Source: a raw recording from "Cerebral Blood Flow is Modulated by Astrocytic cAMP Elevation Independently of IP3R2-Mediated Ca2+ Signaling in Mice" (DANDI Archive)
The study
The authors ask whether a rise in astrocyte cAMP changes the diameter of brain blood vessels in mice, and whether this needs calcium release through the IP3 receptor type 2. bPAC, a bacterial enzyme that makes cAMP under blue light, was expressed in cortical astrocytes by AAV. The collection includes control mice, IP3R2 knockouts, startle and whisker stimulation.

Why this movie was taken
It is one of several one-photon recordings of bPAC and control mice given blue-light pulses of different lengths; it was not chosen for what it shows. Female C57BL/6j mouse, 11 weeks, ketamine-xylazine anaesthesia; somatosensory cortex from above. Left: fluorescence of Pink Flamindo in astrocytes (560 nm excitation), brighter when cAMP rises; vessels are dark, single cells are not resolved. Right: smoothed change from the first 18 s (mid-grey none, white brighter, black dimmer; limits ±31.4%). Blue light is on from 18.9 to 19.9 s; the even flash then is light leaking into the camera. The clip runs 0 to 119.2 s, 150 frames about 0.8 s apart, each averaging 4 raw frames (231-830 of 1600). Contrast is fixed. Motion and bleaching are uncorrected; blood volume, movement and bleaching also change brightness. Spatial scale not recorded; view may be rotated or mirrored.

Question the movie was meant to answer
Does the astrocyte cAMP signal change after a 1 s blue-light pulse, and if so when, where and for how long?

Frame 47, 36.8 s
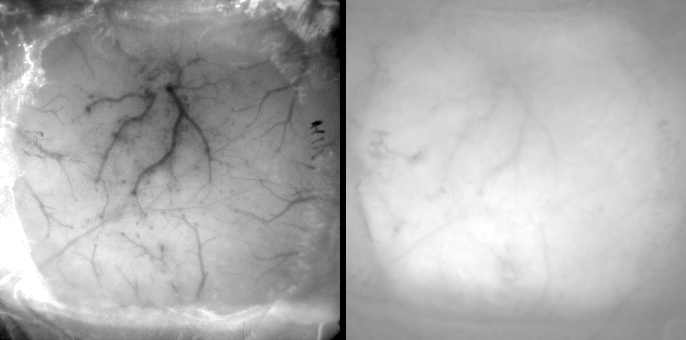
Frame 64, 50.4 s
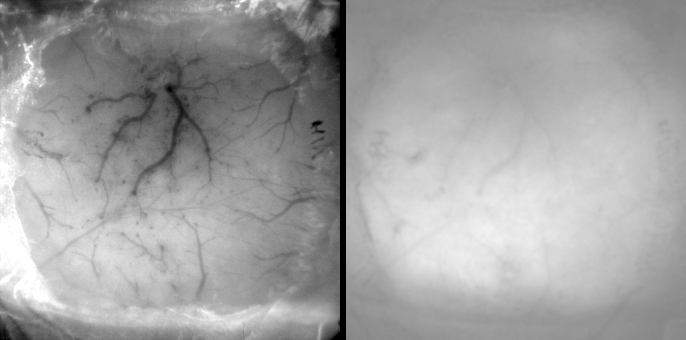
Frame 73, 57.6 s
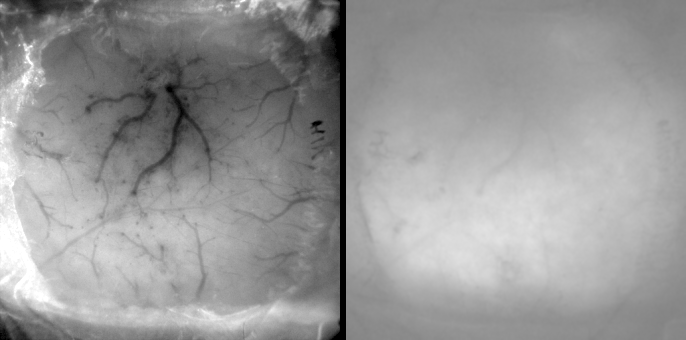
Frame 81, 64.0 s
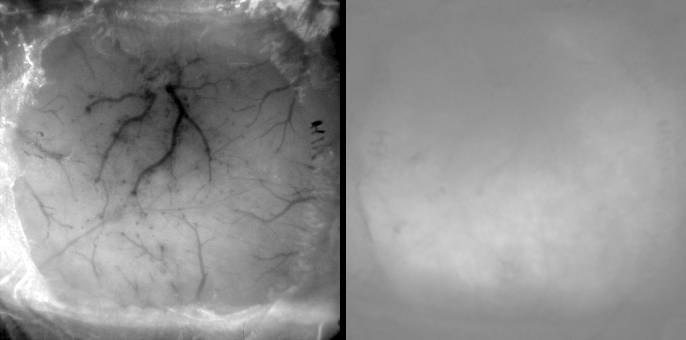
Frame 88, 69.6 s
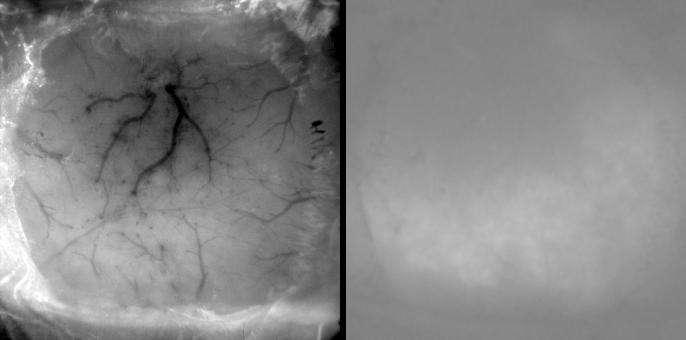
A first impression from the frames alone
The delayed, steepening decline may be one ordinary exponential of about 8-10 s seen through a saturating sensor. Seen: the signal stays flat, then falls fastest late. The fractions of peak in the notes are about 91, 67, 47, 29 and 17% around the trunk at 36.8, 50.4, 57.6, 64.0 and 69.6 s. In the strongest region they are about 95, just over 80, 70, 56, 42, 26 and 10% at 36.8, 50.4, 57.6, 64.0, 69.6, 75.2 and 83.2 s. Inference: if the sensor binds cAMP hyperbolically and the observed peak is its ceiling, fraction/(1-fraction) is proportional to cAMP. Transformed this way, the trunk values fall almost as a straight log line with a time constant near 8 s. The strongest region gives about 10 s, steepening late, where a 1-2% downward drift would mimic faster loss. Both lie close to the roughly 10 s dark decay of bPAC cited in the notes. The long response therefore need not mean slow or saturated phosphodiesterases. It could be bPAC's own shut-off, starting from cAMP far above the sensor's affinity, with breakdown following quickly. This weakens the summary's point that the signal outlasts bPAC.

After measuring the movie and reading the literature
Longer light slowed cAMP loss in one mouse
In one mouse, a 3 s flash made the astrocyte cAMP signal fall about twice as slowly as 1 s flashes did, which a fixed exponential loss seen through a saturating sensor cannot explain, although with only one 3 s recording a change in the animal's state is not excluded.

Said first: the deciding tests were not available. There is one 3 s recording, from one mouse; its fall is unfinished when the excerpt ends at 119.2 s; and there is no inhibitor or second sensor. The slowing is seen; its cause is not tested.

A one-second blue flash loads astrocytes with cAMP made by bPAC. The Pink Flamindo signal rises, holds, then falls late. The first reader proposed that this hides one 8-10 s exponential, perhaps bPAC switching off, seen through a saturated sensor.

The observation stands. The percentages are reproduced within about two points, and the trunk gives a nearly straight logit line, 8.0-10.4 s after drift correction. Across 298 blocks tau is 9.6 s, IQR 9.1-10.0. The strong region still steepens, from 10.5 to 8.2 s. The delayed fall occurs in 5 of 5 bPAC movies and not in the one control, but the uniform 8-10 s tau holds in only 2 of 5, both from this mouse.

The same mouse given 3 s of light offers a stronger test. Exponential cAMP loss through a fixed sensor should only be delayed by a larger dose; synthetic data give a near-constant 10-11 s. The real lag grows from about 6 s at 80% of peak to 18 s at half and 26 s at 20%, in 135 of 135 (correlated) blocks under every drift assumed. Two 1 s recordings agree within 1 s. Median tau is 18.7 s after 3 s, against 9.6 and 10.0 s. A fixed bPAC shut-off does not predict this (inference).

With shared kinetics, saturable loss plus a saturable sensor fits best; first-order loss leaves 1.5-2.1 times its residual, and an unsaturated sensor fits worse still. So sensor saturation (Kd 7.2 uM, Hill 1.01) probably shapes the plateau. These fits put the ceiling roughly 50-80% above the 1 s peaks, against the reader's assumption that the peak is the ceiling; this is weakly constrained.

Against my reading: within 247 the fall is delayed by up to 15 s between places while tau barely changes; the fitted dose ratio is 1.4-1.5 rather than 3; the 3 s curve leaves its plateau early; and a plain logistic suffices around the 247 trunk. A changed loss rate in recording 249 therefore remains a serious rival. In 305 and 232 slower falls accompany longer ones, which either view allows.

Processing: averaging to 0.8 s and smoothing cannot make lags of 6-26 s. Clipped blocks were excluded. The early cut-off affects the 249 baseline, hence the drift range tested. Summing light over depth mixes cells; a simple spread of rates did not rescue first-order loss.

The source paper could not be found. Logistic falls through saturable sensors (PMC8528867) and light-dependent duration (PMC5544736) are known; what is left as new is the slope change with dose in this one mouse.

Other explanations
1. First-order loss whose rate differed in recording 249 (anaesthesia, temperature, ATP, order effects). About 30%. For: n=1; recording order not established; 249 alone fits a logistic well around trunk and top (rms 0.16, 0.12); tau is nearly uniform over 15 s of delay within 247. Against: the two 1 s recordings agree within 1 s. Longer-lasting places also fall more slowly within all four 1 s movies (Spearman midpoint vs tau 0.48, 0.80, 0.89, 0.87), but this is equally expected if the loss rate differs by place.
2. The reader's hypothesis: one first-order loss or bPAC shut-off at 8-10 s through a saturated sensor. About 10%. For: nearly straight logit in 247 and 246; Hill 1.01. Against: tau 17-20 s after 3 s light and a growing lag, unless rival 1 holds.
3. Different first-order rates mixed across cells or depth. About 5%. Against: spread in k did not improve the joint fits (trunk 0.413 to 0.411, others unchanged); only a simple log-normal spread was tested.
4. Blood volume, bleaching, motion or clipping as the main cause. About 5%. Against: control nearly flat, no motion, other branches' width changes about 4% or less. A few percent of contamination remains possible.

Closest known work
Nearest: PMC8528867 (opened). Epac FRET-FLIM after caged-cAMP release in HeLa cells; the fall is fitted with a logistic 'for pragmatic reasons', noting that the sensor is saturable and that several PDEs prevent one Vmax. Same: sigmoid fall through a saturable sensor. Left as new: the change of slope with light dose in living cortex, in one mouse.
PMC5544736 (opened): Pink Flamindo Kd 7.2 uM, Hill 1.01; with bPAC in HeLa cells, peak and duration depend on light duration. Same sensor and enzyme; no kinetic model in the passages read.
PMC8522238 (opened): cAMP-evoked currents in neurons; bPAC currents decay with a 10 s half-time; longer pulses give larger, longer currents. A cell current, not the enzyme's dark decay.
PMC13360413 (opened): bPAC-F198Y with a red Epac sensor; saturating pulses give a plateau and recovery in about 400 s; in a separate experiment IBMX slows recovery. Supports PDE-limited recovery in cultured cells.
PMC6937261 (opened): OaPAC photocycle; no bPAC lifetime in the passages read. Stierl 2011, the primary bPAC paper, was not found, so the 'about 10 s dark decay' was not verified here.

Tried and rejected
Linear sensor with Michaelis-Menten loss: poor single-movie fits (rms 1.07 vs 0.30 around the 247 trunk; initial load was bounded) and the worst joint fits.
bPAC decay added to the models: little gain for first-order loss (trunk 249 rms 0.572 to 0.520, right unchanged); for saturable loss the trunk improved (0.338 to 0.301), so some slow shut-off is not excluded.
Estimating the ceiling from raw brightness: illumination and baseline differ between recordings. Offsets giving the most uniform 3 s/1 s ratio are 2850-3200 units, and 3 s peaks are then about 10% above 1 s peaks; without offset the sign depends on the pair (1.24 against 246, 0.94 against 247). Not decisive.
Trunk narrowing: attributed to display-floor clipping.

